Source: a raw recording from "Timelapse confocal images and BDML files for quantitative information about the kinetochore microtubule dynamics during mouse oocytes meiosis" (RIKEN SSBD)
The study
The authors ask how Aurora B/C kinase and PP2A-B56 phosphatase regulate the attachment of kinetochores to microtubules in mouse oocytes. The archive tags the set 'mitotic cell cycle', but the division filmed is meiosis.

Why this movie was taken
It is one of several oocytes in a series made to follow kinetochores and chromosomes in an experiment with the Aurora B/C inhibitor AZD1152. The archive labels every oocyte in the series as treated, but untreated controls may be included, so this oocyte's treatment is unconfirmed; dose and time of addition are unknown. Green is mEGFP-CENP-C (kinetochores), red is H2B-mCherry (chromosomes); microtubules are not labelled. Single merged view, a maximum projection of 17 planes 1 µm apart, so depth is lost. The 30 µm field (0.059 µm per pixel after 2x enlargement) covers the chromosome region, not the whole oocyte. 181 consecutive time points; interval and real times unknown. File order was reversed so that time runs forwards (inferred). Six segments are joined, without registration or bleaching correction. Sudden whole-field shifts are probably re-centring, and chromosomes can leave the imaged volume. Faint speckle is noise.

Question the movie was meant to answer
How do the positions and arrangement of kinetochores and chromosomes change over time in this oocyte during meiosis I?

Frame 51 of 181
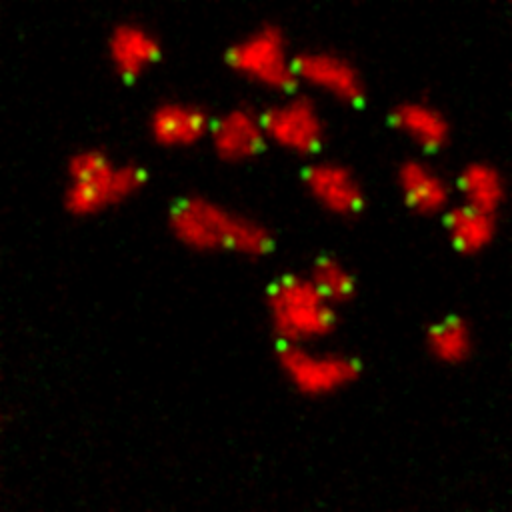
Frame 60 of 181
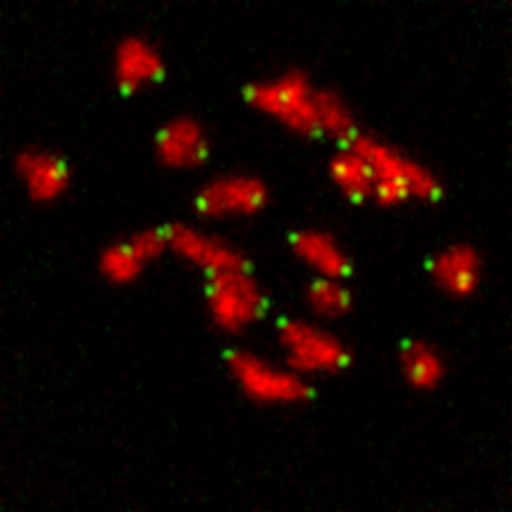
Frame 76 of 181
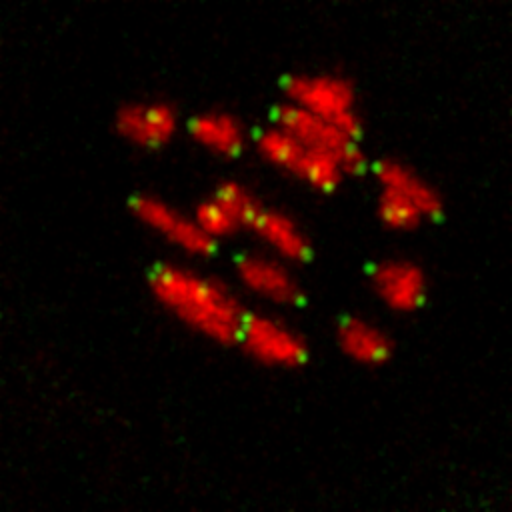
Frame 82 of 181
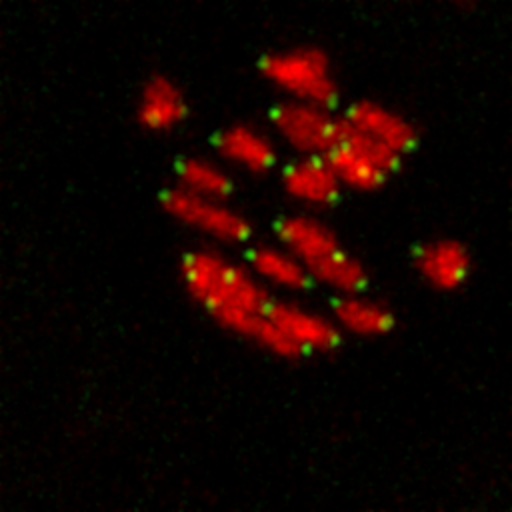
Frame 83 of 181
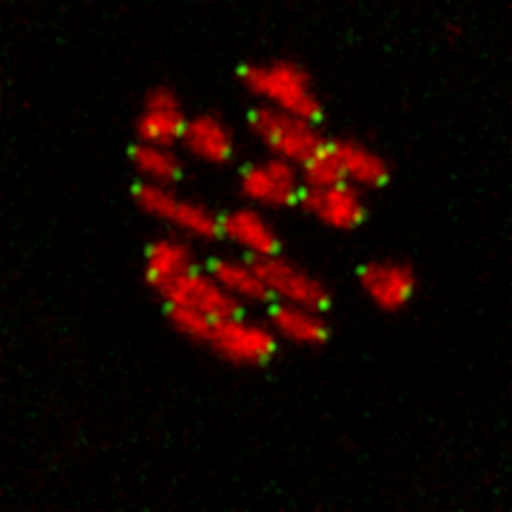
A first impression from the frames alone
Outliers at both spindle ends point both kinetochores inward, not toward the nearer pole. Frames: at frames 51-67 the compact outliers at both ends carry both CENP-C spots on the side facing the set, arms outward; one stays this way until it joins the band at frame 83. Known: a bivalent held only by its nearer pole and lying between that pole and the equator should point its kinetochores at that pole. Inference: the outliers either lie outside a spindle shorter than the 27-28 µm chromosome spread, with kinetochores captured from inside, or are held by the farther pole. Either differs from ordinary mono-orientation and would explain how they move inward without opening. The notes record the orientation but do not draw this consequence.

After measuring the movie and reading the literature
Stray chromosomes often face kinetochores towards the group
In this mouse egg cell, three of the four chromosome pairs lying farthest from the main group turned both attachment points inward; the same was common in two other egg cells but not in a third, and without labelled spindle poles the cause cannot be told.

What this finding most needs, spindle poles and microtubules, was never imaged. Only the facing of kinetochores relative to the chromosome group can be tested.

That facing is real in this oocyte, within limits. Of four bivalents tracked more than 11 um from the group centre, three faced both kinetochores inward (18 of 18, 17 of 17 and 22 of 22 scored frames) and none faced both outward. The fourth, on the right, was split in 13 of 15 frames. The inward offset grows with distance, and random rotation of time blocks did not reproduce the alignment. Maximum projection hides true angles and depth but cannot create a consistent in-plane inward displacement.

The wording was too broad. 'Both ends' rests on one of two right-hand bivalents. 'Inward without opening' fits the two upper-left bivalents, which join the group near frames 64 and 83, the second after brief ambiguous frames. The lower-right bivalent opens by frame 69 while still 10.7 um out, and the right one opens clearly by frame 76.

Other oocytes are mixed. Inward facing holds in 7 of 7 tracklets in 120713_L11, including both ends at once near frames 77-79, and in 5 of 8 in 120716_L13. In 120716_L11 it holds in only 1 of 7, so the finding does not repeat there. In 120716_L13 it also occurs off the stretch axis, which fits capture from the surface of a microtubule mass as well as from a pole. Treatment is unknown in all four movies.

The best guess, at about 60%, is that these bivalents lie outside or at the edge of a forming spindle and are engaged from inside, arms trailing. This is inference. If the pole lies inside the outlier, inward is also toward the nearer pole, and the case is ordinary mono-orientation behind a pole. Holding by the farther pole, or no attachment at all, is not excluded. I therefore mark the interpretation as 'cannot tell'.

The nearest paper I opened is a review of polar chromosomes, which already describes mono-oriented chromosomes facing the equatorial plane and chromosomes behind poles, mainly in somatic cells. Work in mouse oocytes describes chromosomes congressing on a spherical spindle before it elongates. What remains is a count in a few oocytes, and even that may be in the likely source paper or Kitajima 2011, neither of which could be read. The one detail worth imaging with a pole marker is the lower-right bivalent, 1 of 4, which opened while still far from the group.

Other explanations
1. Engaged from the surface of a microtubule ball or rosette without a defined pole (about 20%; overlaps the best guess). For: in 120716_L13 inward facing is also seen off-axis (median 0.63 um). Against: main has a clear common stretch axis (mean resultant 0.89) and its far measurements are mostly on it.
2. Inside the spindle and held by the farther pole (about 12%). For: inward facing and inward travel. Against: nothing shows poles beyond the outliers; not separable without a pole marker.
3. Not attached, arms left outward by nuclear-envelope geometry or contraction (about 6%). For: microtubules unseen. Against: facing kept for 17-22 scored frames in each of three main bivalents, then merging or opening.
4. Projection, drift or segmentation artefact (about 2%). Against: in-plane displacement, per-frame reference, rotation null, threshold check in main.
Drug effect: untestable.

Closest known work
Nearest opened: PMC9101661 (review, mainly somatic cells). It describes mono-oriented chromosomes near one pole 'either facing the equatorial plane or the spindle periphery', and chromosomes behind poles as a recognised class. Same: equator-facing chromosomes far from the equator. Differs: no mouse-oocyte orientation measurement in the passages read.
PMC12457643 (opened; mouse oocyte MI): the spindle starts spherical, chromosomes congress along its surface to the belt, then elongation stretches them. Same cell and stage; no outlier orientation in passages read.
PMC5832872 (opened in passages; human cells): lateral attachment in the prometaphase rosette. Differs: mitosis.
PMC13258745 (opened in passages; human cells): chromosomes behind poles pushed inward by actomyosin, then congress. Differs: mitosis; orientation not the point.
PMC3898714 (opened): states that many bivalents undergo error correction before stable biorientation.
PMC7253481 and PMC12214816 (keyword reads): nothing relevant found.
Left as new: only the count of inward-facing outliers in these oocytes, unless the two unread papers already have it.

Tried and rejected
Random orientation in main: rejected by block-rotation null. Depth artefact as sole cause: rejected, the displacement is in-plane. 'All outliers' and 'inward without opening' as rules: rejected. General repeat in every oocyte: rejected, 120716_L11 1 of 7 tracklets, although its pooled mean cosine 0.46 still exceeds its null bound 0.23. Along-axis effect as a rule: rejected; in 120716_L13 and 120716_L11 on-axis far measurements have both spots inward along the axis in only 40% and 6%, with both away in 11% and 5%. Could not run: pole, microtubule, 3D and drug tests. 120713_L11 gave no axis result because too few elongated bivalents passed the filter. Tracks: upper-left 2 was lost at the frame 65-66 field jump and recovered; values for it and for lower-right from frame 83 on belong to another object and are discarded.

